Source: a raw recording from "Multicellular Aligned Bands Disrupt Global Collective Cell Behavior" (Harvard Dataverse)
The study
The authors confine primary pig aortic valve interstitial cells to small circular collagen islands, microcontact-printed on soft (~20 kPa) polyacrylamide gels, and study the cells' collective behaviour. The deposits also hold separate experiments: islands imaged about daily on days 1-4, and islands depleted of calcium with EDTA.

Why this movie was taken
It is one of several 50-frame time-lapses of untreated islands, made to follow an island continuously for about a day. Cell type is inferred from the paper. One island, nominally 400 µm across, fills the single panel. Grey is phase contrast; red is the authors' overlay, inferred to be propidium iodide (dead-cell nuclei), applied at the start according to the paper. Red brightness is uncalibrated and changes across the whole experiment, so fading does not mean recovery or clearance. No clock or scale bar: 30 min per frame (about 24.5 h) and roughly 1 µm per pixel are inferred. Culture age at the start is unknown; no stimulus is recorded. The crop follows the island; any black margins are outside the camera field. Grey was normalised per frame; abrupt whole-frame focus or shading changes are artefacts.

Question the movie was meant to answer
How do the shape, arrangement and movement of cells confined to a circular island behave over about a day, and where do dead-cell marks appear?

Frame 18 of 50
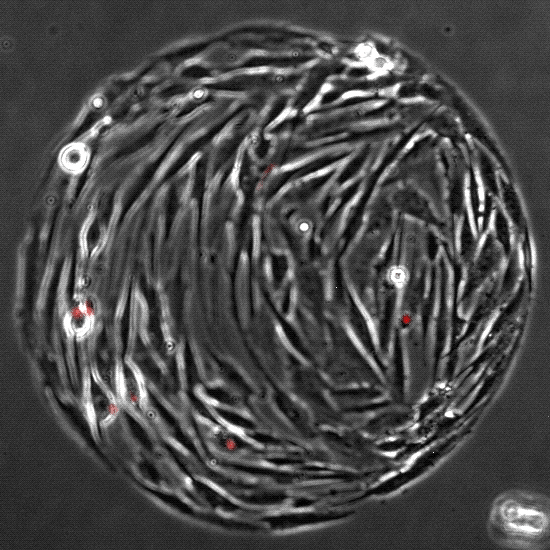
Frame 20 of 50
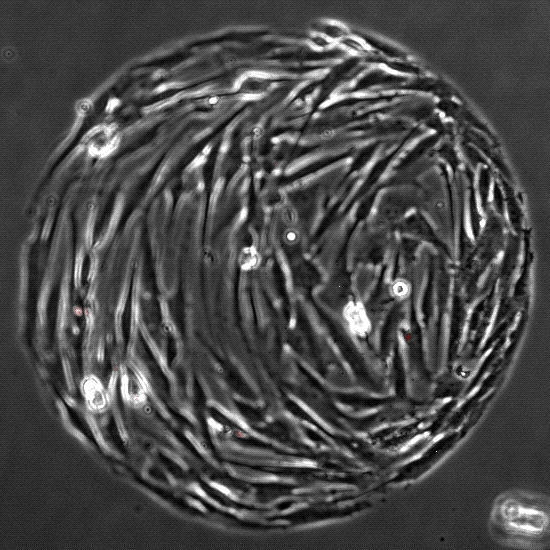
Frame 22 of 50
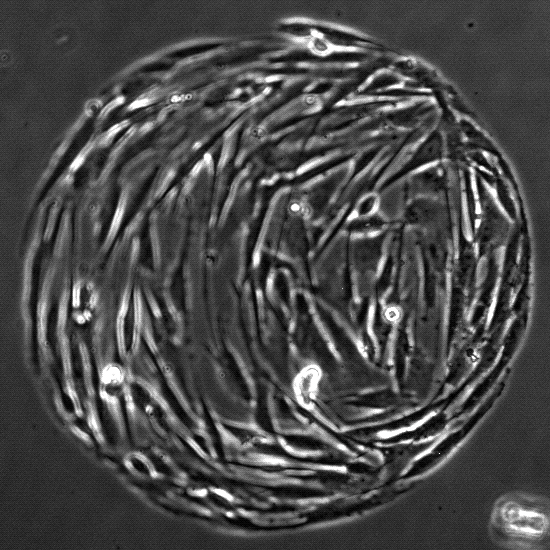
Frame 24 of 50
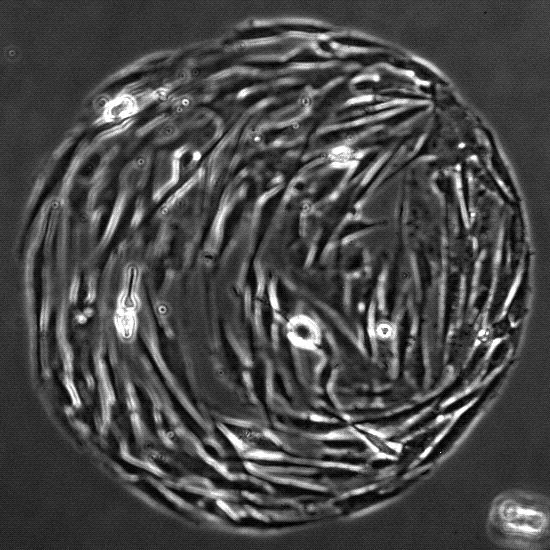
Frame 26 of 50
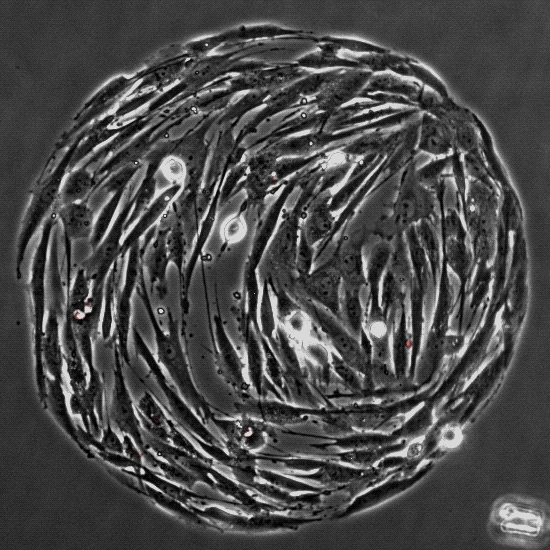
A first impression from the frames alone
One dead remnant is carried steadily inward, from the peripheral zone almost to the centre, while a neighbouring remnant stays put. Seen: on the contact sheets this mark lies roughly 120 panel pixels from the centre at frame 17 and only about 30 at frame 50. In the close-ups it moves almost monotonically toward the top from frame 26, by roughly 85 µm in 12 h, and faster from about frame 43. The faint mark to its left stays within about 15 µm over the same frames, and the left-hand pair hardly moves, so island recentring cannot explain it. The notes describe interior movement as local and often reversed; this track is long and persistent, and it runs near the lower wedge. Inference: the wedge may act as a half-turn defect that drives flow along its axis, or one host cell may be migrating with the remnant. In other active nematic cell sheets, such defects can drive directed local flow.

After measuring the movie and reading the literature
One dead-cell fragment drifts toward the island centre
In a small round patch of heart-valve cells, one of six stained dead-cell fragments moved about 110 pixels toward the middle in the last 12 hours, apparently moved by the living cell or cells touching it, while another moved about twice as far along the edge.

First, what cannot be tested: engulfment. These phase-contrast frames have no membrane label or depth. The test of carriage that could be run came out mixed.

Valve interstitial cells confined to a disc align in curved bands, and dead cells among them carry a red nuclear mark. One of six linked marks moves far inward between frames 26 and 50: 113 px, from 160 to 48 px from the centre, 20 of 23 steps inward. Fixed debris shifts 3 px or less, so recentring is excluded. The stain is unreadable in frames 21-25, but a granular cluster persists beside the mark, which returns 8 px away. A 29 px jump at frames 45-46 leaves identity less sure, though 69 px of inward travel precede it.

The first reader's framing needs narrowing. In frames 1-17 the same mark drifted outward. Another mark travels 236 px along the rim, and an outer mark earlier went out and back. Remnants here go inward, along the edge, or nowhere.

What moves it? With red pixels masked, texture 9-24 px away follows the mark in 14 of 24 steps, against 9.6 by chance (p=0.007); for the rim mark 9 of 15 against 5.6 (p=0.03). Farther out the match is at or near chance. The rim mark also appears inside one sliding dark cell, and the inward mark lies within or on spread cells. This favours carriage by a host cell. Against it, only 2 of 10 large steps were matched, so more than half the distance has no measured carrier. Earlier unmasked patch sums could have followed the red overlay itself and are not used.

The half-turn defect gets limited support. A +1/2 defect sits at the lower wedge, cells on its axis drift inward at about 2.5-4 px per frame, and the lower sector has the strongest inward drift. But the mark stays 90-173 px away, and averaged flow carries a tracer only 30 of 113 px. Averaging dilutes single-cell motion and matching misses fast steps, so this is not decisive.

Among three other islands one has a comparable inward track (8-1, 1 of 8 marks); 6-1 (0 of 1) and 9-1 (0 of 5) do not, with faint stain. Thirty-minute sampling and faint stain could exaggerate jumps, but cannot create the 69 px slow drift.

Clearance by fibroblasts is long established (PMC5712531); fibroblasts at +1 defects showed no broad inward flow (PMC10372565). The source paper could not be read. What is left as new is one path in one island.

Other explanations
1. Flow driven by a half-turn (+1/2) defect at the lower wedge: about 15% as main driver. FOR: a +1/2 defect is present; inward flow on its axis about 2.5 px/frame at the core, about 4 px/frame 80 px up-axis (SEM about 0.75, frames not independent); the lower sector drifts inward 42-57 px against a median of 22 px. Flow within 45 px of the mark sums to 50 px inward (red not masked). AGAINST: the mark is 90-173 px from the defect; a tracer moved by the averaged flow covers 30 of 113 px; ring flow at 35-80 px sums to 17 px. PIV misses fast steps, so it is not decisive. One defect, one island.
2. Mark replaced by another during f21-25 or at a late jump: about 15%. FOR: no readable red in f21-25; 29 px step not confirmed by texture. AGAINST: granule cluster continuity, 8 px gap, no second mark nearby. Before that step (f26-45) the mark already moved 69 px inward.
3. Random cell wandering: directions differ between the six marks, so the inward direction may be chance. This is compatible with host carriage and needs no special inward cause.
4. Recentring or stage drift: under 2%.
5. Remnant floating or sliding on top of cells: about 8%; would fit the late jumps, not the close-range co-motion.

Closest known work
- PMC5712531 (opened, passages; nearest known): review stating that fibroblasts, endothelial and epithelial cells engulf apoptotic cells and mesenchymal cells clear corpses in macrophage-less embryos. Same: clearance by ordinary tissue cells. Differs: Drosophila ovary focus; no carriage of remnants in confined valve cells in the passages read. Left as new: only one well-followed path in one valve-cell island.
- PMC10372565 (opened, passages): fibroblasts at imposed +1 defects move azimuthally with no broad inward flow; cites accumulation at +1/2 defects in other cells. Same: aligned fibroblast-like cells at defects. Differs: +1 defects on ridges, no dead-cell tracers.
- PMC11390485 (not opened; abstract): epithelial and mesenchymal cells digest neighbouring corpses; different tissue.
- PMC3485219 (not opened; abstract): phagosomes holding apoptotic cells in a non-professional phagocytic line; different question.

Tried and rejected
- Swap test over f21-25 by granule cluster: no swap seen, not proven.
- Drift test: 3 px or less.
- PIV: imposed shift recovered exactly, rotated-frame floor measured; per-step correlation with the mark 0.64 in x, 0.30 in y. Averaged-flow tracer falls short.
- Unmasked patch matching: contaminated by the overlay and unstable between windows (small window gives -130 px in x); replaced by the masked test, which failed for most large steps. The unmasked test also failed on the early out-and-back rim mark (1-2 of 12 steps matched).
- Defect locator: recovers a synthetic defect.
- Automatic island radius was wrong in several other-movie blocks; r/R quoted only for 8-1 f26-50 (diameter 453 px).
- Literature searches for carriage or inheritance of engulfed remnants: no direct match; titles and abstracts only.
- Not run: membrane or depth imaging, per-cell segmentation; not possible with these data.

